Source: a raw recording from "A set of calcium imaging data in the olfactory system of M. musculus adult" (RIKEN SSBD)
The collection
Two-photon GCaMP imaging (Olympus FV1000) of sensory neuron cell bodies, their axon terminals in olfactory bulb glomeruli, and mitral/tufted cells in living adult mice. It was made to compare activity during nasal airflow (natural breathing, artificial sniffing or continuous flow) and during odors at several dilutions.

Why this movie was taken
It is one odor trial of many, not chosen for what it shows. A tracheotomized mouse expresses the calcium sensor GCaMP3 in mitral/tufted cells; the structures are inferred to be their dendrites in glomeruli. Odor: hexanoic acid, 1:100 (from the file name). Artificial sniffing, about one cycle per 0.6 s (inferred). Odor onset, about 55 s, is inferred from signal timing in sampled trials; offset is not given. Both panels show the same 509 x 509 µm field. Left: fluorescence. Right: dF/F against the mean of 48-53 s (black no change; red, yellow, white increasing; blue, cyan decreasing). 88 frames, 0.429 s apart, 3-frame running mean, 39.9 to 77.3 s of an 81 s recording. No motion or bleaching correction; sniffs are not resolved and flicker may be aliasing.

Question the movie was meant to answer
Does fluorescence in this field change around the odor, and if so where, when and in which direction?

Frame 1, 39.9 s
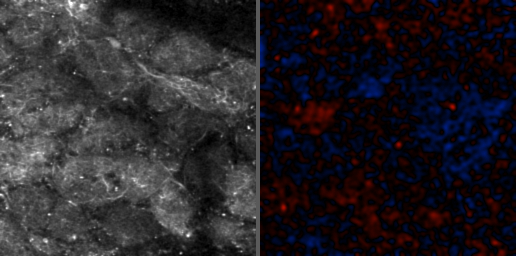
This is the glomerular layer of the olfactory bulb, where each rounded, finely textured territory is probably one glomerulus filled with the dendritic tufts of mitral and tufted cells. Thin bright processes crossing between territories are likely their dendrites, and a small bright swelling on one could be a tufted cell body. The dark gaps probably hold unlabelled juxtaglomerular cells and vessels.

From other work, sensory neurons sharing one odorant receptor converge on a glomerulus and release glutamate onto these tufts, while local interneurons inhibit them. Calcium enters the dendrites as they depolarize, and GCaMP3 brightens. Airflow alone can also drive sensory neurons, and the tracheotomy lets artificial sniffing set that drive independently of breathing. Hexanoic acid will test which glomeruli gain or lose activity on top of it.

Odor is still about 15 s away, so this is the sniffing baseline. Most tufts are near their reference level, but one glomerulus-sized patch is slightly above it, while another patch and a broader region are slightly below. Because the reference comes later, at 48-53 s, these offsets could be slow, glomerulus-specific fluctuations in ongoing activity, though aliased sniff signals or slight tissue movement could contribute. The isolated specks are too small to read as glomerular responses.

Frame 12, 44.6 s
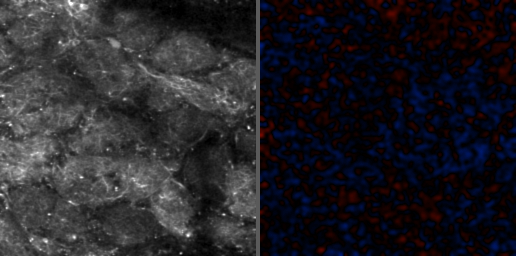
The tufts stay in their sniffing baseline, with ongoing activity drifting weakly and no lasting change. The glomerulus-sized patch that began slightly above reference on one side of the field strengthens a little about a second later, then fades into the background by about 42.5 s. Its fit to a single tuft territory suggests a brief, shared rise in dendritic calcium, since sister mitral and tufted cells receive common sensory input and are coupled within their glomerulus. Its fading would then reflect calcium being pumped out and GCaMP3 releasing it, although smoothing blurs the time course and aliased sniffing or small focus shifts could still contribute.

The broad low region across the field nearly disappears, then returns faintly by 44.6 s, so it is not a steady inhibited state. Weak rises in a few other territories also come and go. Tuft structure is unchanged, and an odor response will have to exceed these fluctuations or outlast them.

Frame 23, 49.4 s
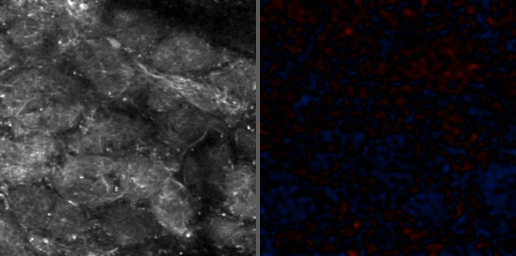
The tufts are still fluctuating around their sniffing baseline, several seconds before the inferred odor onset. The large oval, the tapered glomerulus and the tissue around them rise weakly about every 1.5 s, near 45.5, 47.2 and 48.5 s, and fall between. That is the false beat that 0.6 s sniffs produce when sampled every 0.43 s, and the beat shifts along the scan as a slow frame crossing the sniff cycle would make it. These tufts therefore probably carry small sniff-locked calcium signals during clean airflow, as bulb neurons do without odor in other mice (PMC7378796), although movement linked to the airflow could add to them.

A steadier change is in a dim territory beside a curved process, probably a dendrite: it stays slightly below reference from about 44.6 to 47.6 s, then is close to it by 48.1 s. Tuft calcium could be recovering from a lull in sensory drive or from local inhibition. The neighbouring process also becomes clearer, and a faint arc of increase follows it at 48.5 s, so a small focus shift is an equally good explanation where resting fluorescence is low.

The reference window has now begun, so smaller deviations are partly expected and do not show that the circuit has quieted.

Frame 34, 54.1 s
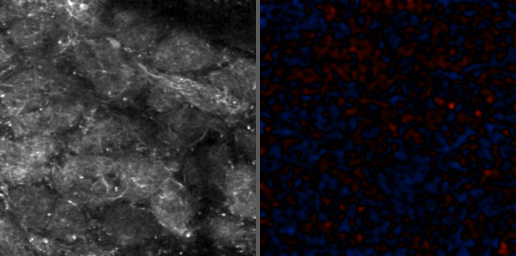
The mitral/tufted tufts are still in their sniffing baseline, and no glomerulus has begun a lasting response by 54.1 s, about a second before the inferred odor onset. The clearest fluctuation involves several brighter glomeruli together: the tapered one and one at the field's edge are slightly below reference at 49.4 s, and both rise weakly at 53.2 s along with part of a larger bright territory. By 54.1 s the rise is gone.

Such shared rises could reflect sniff-driven sensory input reaching several glomeruli at once. Sampling 0.6 s sniffs every 0.43 s would produce a false beat of about 1.5 s, which the running mean would only weaken, so the apparent timing need not be real. Different sniff phases during each scan could also help explain why the two halves of the field sometimes change in opposite directions.

At 54.1 s the curved process, probably a dendrite, dims as nearby specks brighten, which supports a small focus shift more than local calcium change.

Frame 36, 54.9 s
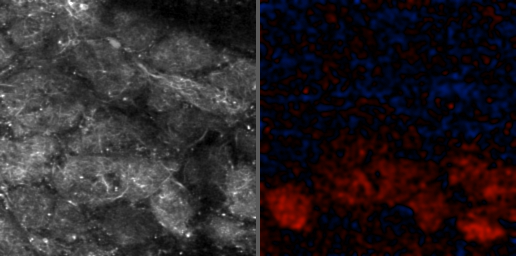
Several glomeruli now begin a coordinated rise in mitral/tufted dendritic calcium, close to the inferred odor onset. At 54.5 s only faint increases appear in the large oval glomerulus and near the field's edge. By 54.9 s GCaMP3 brightens across the large oval, the tapered glomerulus beside it and the edge territories, most strongly in two dimmer tufts on opposite sides, by about 12-15%. Hexanoic acid has probably reached sensory neurons feeding these glomeruli, whose glutamate depolarizes the tufts and lets calcium in.

The increases fill whole territories while dendrite positions stay stable, so focus shift is unlikely to be the main cause. The dark territory between the edge and tapered glomeruli stays at reference, suggesting selective drive; local inhibition there is possible but unproven. The dark glomerulus beside the curved process rises weakly.

The other half of the field remains near or slightly below reference. Because each image is scanned line by line, it may simply have been sampled before the odor arrived. The running mean may also place the onset slightly early.

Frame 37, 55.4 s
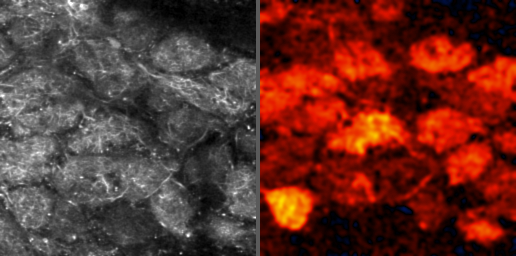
Hexanoic acid now drives most mitral/tufted tufts in the field. Within one frame dendritic calcium climbs steeply in many glomeruli, most strongly in the early-responding tuft near the edge and in the glomerulus beside the large oval. Several dim tufts gain visible dendritic texture as GCaMP3 brightens, while their outlines hold still, so focus shift is an unlikely cause. The half that lagged has joined, which fits line-by-line scanning across odor arrival.

The dark glomerulus beside the curved process, only weakly raised at 54.9 s, now climbs about as fast as its neighbours, so it too receives clear drive.

The response is still uneven: the large oval and tapered glomeruli keep rising, but only to about 10-17% above baseline while the edge tuft passes 50%, and the dim territory between the tapered and edge glomeruli stays near reference. From other work, concentrated odor recruits lower-affinity receptors, and interneurons can curb weakly driven glomeruli. Either could contribute, and sniff-locked fluctuation adds a few percent to the weak signals.

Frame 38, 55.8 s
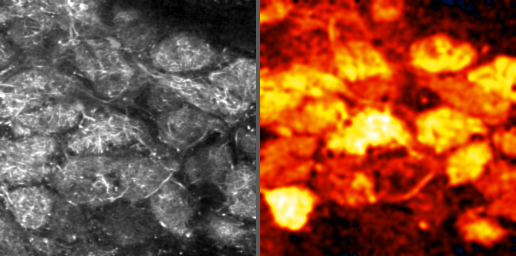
The odor-driven rise keeps building, and the mitral/tufted tufts that led at 55.4 s still lead. Dendritic calcium climbs further in nearly every responding glomerulus, most in the edge tuft and the one beside the large oval. This scaling-up suggests continued sensory glutamate release, with calcium entering faster than it is cleared, although GCaMP3's slow kinetics and the running mean stretch the climb.

Small dark holes within and beside tufts stay low, as expected of unlabelled juxtaglomerular cell bodies. Thin processes now brighten too, including the one along the large oval's margin; calcium may be rising in dendrites outside the tufts, perhaps through spikes travelling along them. The weaker haze between glomeruli could be fine dendrites or out-of-focus light.

Recruitment remains uneven: the large oval rises mainly in one part, while the tapered glomerulus reaches only about 18% above baseline and its dim neighbour about 10%, against more than 100% in the leaders. Weak input or local inhibition could explain this, but no clear decrease below baseline appears in them.

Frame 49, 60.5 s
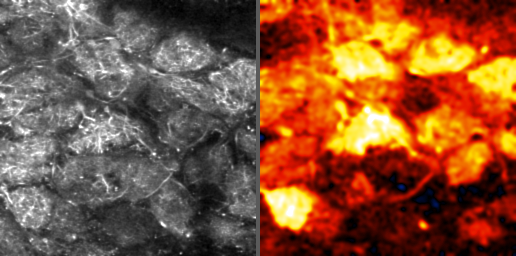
The odor response peaks and then splits by glomerulus. Mitral/tufted dendritic calcium crests by about 56.2 s in most tufts and about a second later in the strong glomeruli toward the dark margin. By 60.5 s the edge tuft and the glomerulus beside the large oval have lost about a quarter of their rise, while the broad territory, the tufts near the curved process and the small edge glomerulus below them have lost about half or more. The strong tufts still imply continued calcium entry, since GCaMP3 alone should not hold a signal for several seconds. Sensory adaptation, presynaptic inhibition and lateral inhibition could each shape these different time courses.

A new glomerulus is now recruited. A territory about 70 µm across, adjoining the edge tuft and only faintly raised for the first three seconds, begins to climb near 58.5 s and is about 25% above baseline at 60.5 s. The glomerulus by the dark margin, between two strong responders, also holds or gains, so the odor has probably not ended. In other mice hexanoic acid can evoke slowly facilitating glutamate release onto tufts (PMC8059884), which would suit such late recruitment.

The large oval and tapered glomerulus lose most of their weak rise. The thin process along the oval stays elevated, though fading, so it may belong to a neuron of another, active glomerulus.

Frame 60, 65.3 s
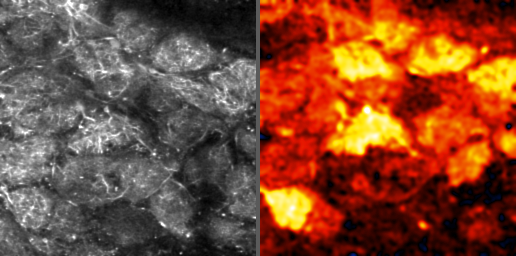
The mitral/tufted tufts settle into a slowly sagging plateau, still sorted by glomerulus. The strongest responders, including the edge tuft and the glomerulus beside the large oval, lose a further 15-20% of their rise but remain far above baseline. The broad territory and the larger tuft near the curved process lose about a quarter of theirs. GCaMP3 would probably have decayed much faster had calcium entry stopped, so sensory input or recurrent tuft excitation probably persists; no sharp drop marks odor offset. Gradual sensory adaptation or presynaptic inhibition could explain the sag.

The late-recruited glomerulus adjoining the edge tuft runs against this sag. It keeps gaining calcium until about 63 s, then declines only slightly. Mitral cells can respond with a slow rise and slow decay in other mice (PMC4219419), and slowly building sensory input is the other candidate.

The process along the oval fades toward its surroundings while the strong tufts hold, so its calcium does not simply track theirs; perhaps spike invasion or dendritic drive weakens. The remaining small dips lie mainly in dark tissue below the smaller tuft near the curved process, where low fluorescence makes them unreliable.

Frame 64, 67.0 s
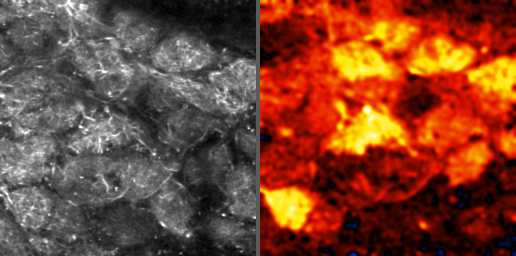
The strong mitral/tufted tufts hold their odor plateau, sagging by roughly a tenth over 1.7 s as the 1.5 s sniff beat rides on it. Continued calcium entry therefore remains likely, and odor offset is still not evident. The intermediate responders keep slipping: GCaMP3 dims slightly in the larger tuft near the curved process and in the small edge glomerulus below the smaller one, which sinks toward background by 67.0 s. Weaker sensory drive or stronger local inhibition could make them fade first. The late-recruited glomerulus adjoining the edge tuft stays raised.

The process along the large oval becomes clearer again from 66.1 s, by only a few percent. That is within the range of the sniff beat, and a process inside the oval also changes from a ring-like signal to a streak, which allows a small focus shift, so neither a new invasion of spikes nor a true recovery of dendritic calcium can be read from it. The oval's dips below reference deepen around 66.1-66.6 s and then mostly fill in, so they do not establish inhibition.

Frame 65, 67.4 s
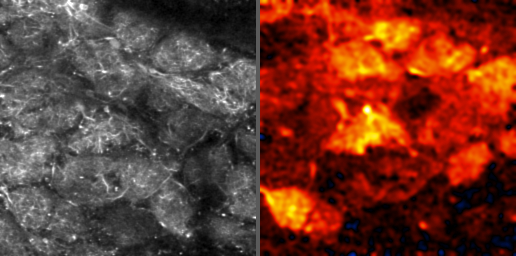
The mitral/tufted tufts abruptly lose part of their odor-driven calcium signal, ending the slow plateau. Within one frame GCaMP3 dims in nearly all the strong responders, including the edge tuft and the glomerulus beside the large oval, which lose nearly a third of their rise, and the broad, weaker territory opposite the curved process falls too. Dendrite positions hold, so focus shift is an unlikely cause. A fall shared by so many glomeruli suggests they have lost a common drive. Odor offset is the likeliest explanation: sensory glutamate release falls and calcium is cleared faster than it enters. The drop is several times larger than the sniff beat, and the running mean may place it slightly early.

The decline is uneven. The glomerulus near the field's dark margin and the smaller tuft near the curved process change less, perhaps through slower decay or lingering input. The late-recruited glomerulus adjoining the edge tuft does not fall at all, so its calcium is not tied to the same abrupt loss. A compact swelling on the central tuft stays brightest; it could be a cell body, where calcium usually clears more slowly than in fine dendrites.

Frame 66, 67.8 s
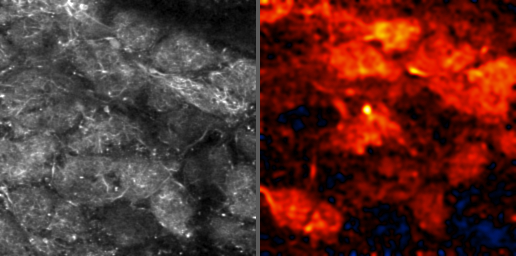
The shared fall deepens. Most strong mitral/tufted tufts now keep only about a third of the rise they held at 67.0 s, a drop many times larger than the sniff beat, which favours odor offset. Its spread over successive frames is not separate evidence, because the three-frame mean stretches any sudden loss; the underlying collapse probably takes a second or less. Without strong sensory glutamate input, calcium is being pumped out faster than it enters. GCaMP3 dims steeply in the central and edge tufts, while the broad territory opposite the curved process reaches or nears baseline, with small patches below it.

Decay is uneven: the glomerulus near the dark margin and the large edge glomerulus on the curved-process side stay elevated, perhaps through lingering input or recurrent excitation. The late-recruited glomerulus adjoining the edge tuft barely changes and is now almost as raised as that tuft. The compact swelling still outlasts its tuft, which fits slower somatic clearance.

The tapered glomerulus instead rises weakly. Release from lateral inhibition is possible, but so is sniff-locked fluctuation. The dips below reference lie mostly in dim tissue and do not establish post-odor inhibition.

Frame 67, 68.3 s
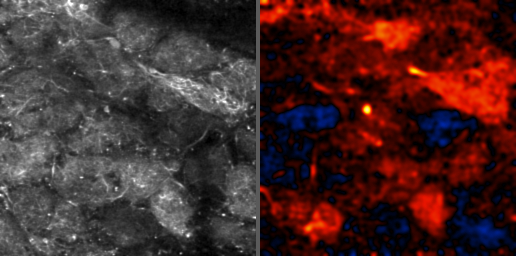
The tufts complete their loss of odor-driven calcium, and the mitral/tufted territories now separate by what remains. The central tuft and the strong glomerulus between it and the dark margin collapse almost to baseline, as does the edge tuft. Its late-recruited neighbour keeps nearly all of its signal, and the dark-margin glomerulus dims but stays elevated. Since all share one sensor, these differences probably reflect lingering sensory or recurrent drive, or different calcium loads.

The large edge glomerulus splits in two: its outer part falls with the strong responders, while the adjoining dendritic bundle brightens, so the two parts do not share one drive. The compact swelling and a short process entering the bundle stay bright, consistent with slower clearance in thicker compartments.

Two glomerulus-sized areas now dip below reference, one in the broad territory and one beside the curved process, along with the small edge glomerulus. Their coherent shape makes post-odor suppression more plausible than before, though low fluorescence or a sniff beat could contribute. The tapered glomerulus strengthens again, as release from lateral inhibition would predict, and its rise now exceeds the usual beat.

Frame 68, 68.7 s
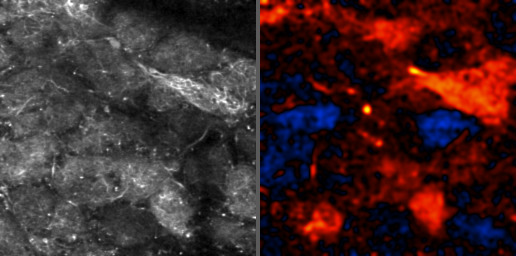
Post-odor suppression now looks more likely, as mitral/tufted dendritic calcium in two regions falls further below baseline, to about 11-12%, while other tufts are still active. The dip beside the curved process fills more of its territory and becomes more even, and the one in the broad territory deepens and spreads. Inhibition by interneurons, spike-triggered hyperpolarization or sensory fatigue that weakens airflow drive could each produce this. In other mice, odor-evoked suppression of mitral/tufted calcium nearly always came with reduced glutamate input (PMC8059884), which favours weakened drive. Bleaching alone should not pick out such patches, but a streak appears along the curved process, so a slight focus shift may contribute there.

The dark-margin glomerulus keeps dimming, and tissue between it and the central tuft slips to or near reference. The bundle of the large edge glomerulus brightens further. Slow calcium clearance alone cannot raise a signal, so renewed or lingering drive is likelier, although a sniff beat may shape part of the step. Its entering process, the compact swelling and the late-recruited glomerulus remain bright. The tapered glomerulus gains again, its third step upward since 67.4 s, which strengthens the case for release from inhibition or new drive over a beat.

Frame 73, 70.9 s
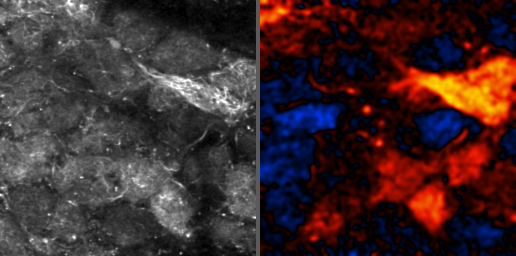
The mitral/tufted tufts are now in a post-odor phase in which some glomeruli gain calcium while others stay suppressed. GCaMP3 in the large edge glomerulus climbs with pauses but no clear reversal for over 2 s. That outlasts the sniff beat and points to renewed calcium entry, not slow clearance. The tapered glomerulus stays raised, part of the adjoining large oval brightens, and a dim territory beyond the curved process rises from about 69.6 s. The tapered glomerulus and that part of the oval were only weakly raised late in the odor, so release from inhibition or rebound firing gains support; mitral cells occasionally show off-responses in other mice (PMC4219419). Lingering odor could also contribute.

The dark-margin glomerulus meanwhile decays nearly to baseline, and the late-recruited glomerulus adjoining the edge tuft fades slowly, so both outlast the strong tufts by seconds. The compact swelling has fallen gradually to about a third of its odor level, fitting its slower clearance. Both suppressed regions persist, the broad one spreads, and a patch above the edge glomerulus dips. Sustained inhibition or weaker airflow drive is likelier than a beat, although a streak along the curved process leaves room for some focus drift there.

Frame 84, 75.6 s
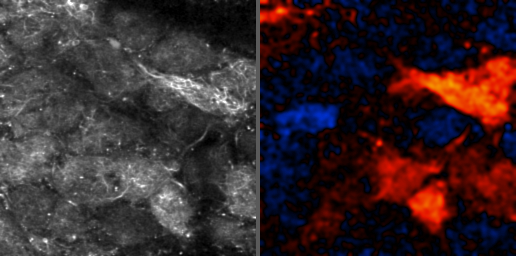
The post-odor phase now relaxes, but at a different pace in each glomerulus. The large edge glomerulus stops gaining calcium and sags slowly, with a brief recovery around 73.9 s that may be sniff-related, yet stays far above baseline at 75.6 s. The tapered glomerulus and the responsive part of the large oval barely change. Other tufts lost most of their signal within about a second of the presumed offset, so continued calcium entry, through lingering odor, airflow drive or release from inhibition, explains these signals better than slow GCaMP3 decay. A brief rebound burst alone is now less likely.

The dim territory beyond the curved process loses most of its rise by 73.4 s, so its late activation was transient, while the edge territory beyond it brightens weakly.

Suppression is also lifting: the dip beside the curved process becomes shallower although the streak along that process persists, so focus drift alone is a poor explanation. The broad low region weakens too, leaving one compact, glomerulus-sized patch still clearly depressed, probably by lasting inhibition or reduced sensory drive.

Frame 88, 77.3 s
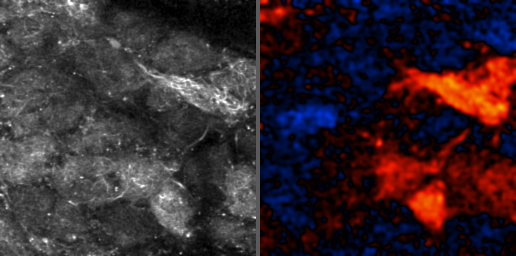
The post-odor state persists to the end of the movie, about 10 s after the presumed odor offset. The large edge glomerulus, the tapered glomerulus and the responsive part of the large oval dim slightly together around 76.4-76.9 s and regain much of that signal by 77.3 s. Such a shared, brief wobble fits the 1.5 s sniff beat, while the signal beneath it implies continuing calcium entry into these tufts. Lingering odor or altered inhibition during airflow could sustain it; slow baseline drift could add to the weaker signals.

Suppression fades unevenly. The dip beside the curved process holds through 76.9 s, then shrinks, but the compact patch in the broad territory does not recover, staying about 14% below baseline. Several former strong responders toward the dark margin also end 4-5% below it, which could be weak suppression or slow drift. The streak along the curved process lengthens toward the large oval. Calcium may be rising along a dendrite linked to that active glomerulus, but so thin a structure could brighten through slight focus drift alone.

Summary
Odorant receptors sort sensory axons into glomeruli, where glutamate depolarizes mitral/tufted tufts and local interneurons restrain them. GCaMP3 reports the resulting dendritic calcium.

From 39.9 to about 54.5 s, during sniffing alone, tufts fluctuated by a few percent without lasting change, largely in a 1.5 s beat that fits 0.6 s sniffs sampled too slowly. At 54.9 s several glomeruli began to rise, and by 55.4 s most had joined. Calcium crested at about 56.2-57.1 s. The edge tuft, the central tuft and several others then held a sagging plateau until 67.0 s, while weaker responders declined further. The large oval and tapered glomerulus rose only weakly and mostly faded. One glomerulus beside the edge tuft joined late, from about 58.5 s. Continued sensory drive, trimmed by adaptation or inhibition, probably shaped these differences.

At 67.4 s the strong responders fell together, most nearing baseline within about a second, probably because the odor ended; the late glomerulus faded over several seconds instead. Two regions then dipped below reference, while the large edge glomerulus's bundle, the tapered glomerulus and part of the oval gained calcium. At 77.3 s that late activity persisted and one patch was still suppressed, so the circuit had not returned to its starting state.

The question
Yes: fluorescence changes strongly around the inferred odor time. The dominant change is an increase in most glomeruli, starting at 54.9 s, widespread by 55.4 s, sustained at 65.3 s and collapsing from 67.4 s. Convincing decreases come mainly afterwards, in the broad territory and beside the curved process (68.3 s). Late increases mark the large edge glomerulus, tapered glomerulus and part of the oval (77.3 s).

The movie answers clearly for the main rise and fall. The later changes are weaker, but the broad-territory dip and the late rises in the bundle and tapered glomerulus also appear in two other hexanoic acid trials of this field, so chance drift is unlikely. Odor onset was itself inferred from signals and offset is not given, so cause and exact latency remain unproven.

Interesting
1. Activity relocates after odor. At 65.3 s the outer part of the large edge glomerulus is about 76% above baseline and its adjoining elongated dendritic bundle about 23%; at 77.3 s the bundle is stronger. These may be two glomeruli, the bundle being driven by release from inhibition or lingering odor. The shift is fairly certain, the cause is not. Sensory-terminal imaging and GABA receptor blockers would help.

2. A glomerulus about 70 µm across, beside the edge tuft, stays nearly silent for three seconds of odor, peaks near 63 s and outlasts the collapse at 67.4 s. It is late in both other trials too, though in one it fades before offset. Slowly facilitating glutamate input, described for hexanoic acid in other mice (PMC8059884), is a good candidate. Imaging glutamate there would test it.

3. A compact swelling on the central tuft, about 10 µm across, is still bright at 68.3 s, after its tuft has collapsed, and falls to a third of its odor level by 70.9 s. Slower calcium clearance in a cell body or thick dendrite is possible, but another presumed cell body in the field falls quickly, so continued firing is also possible. A z-stack would identify it, and faster line scans would compare decay.

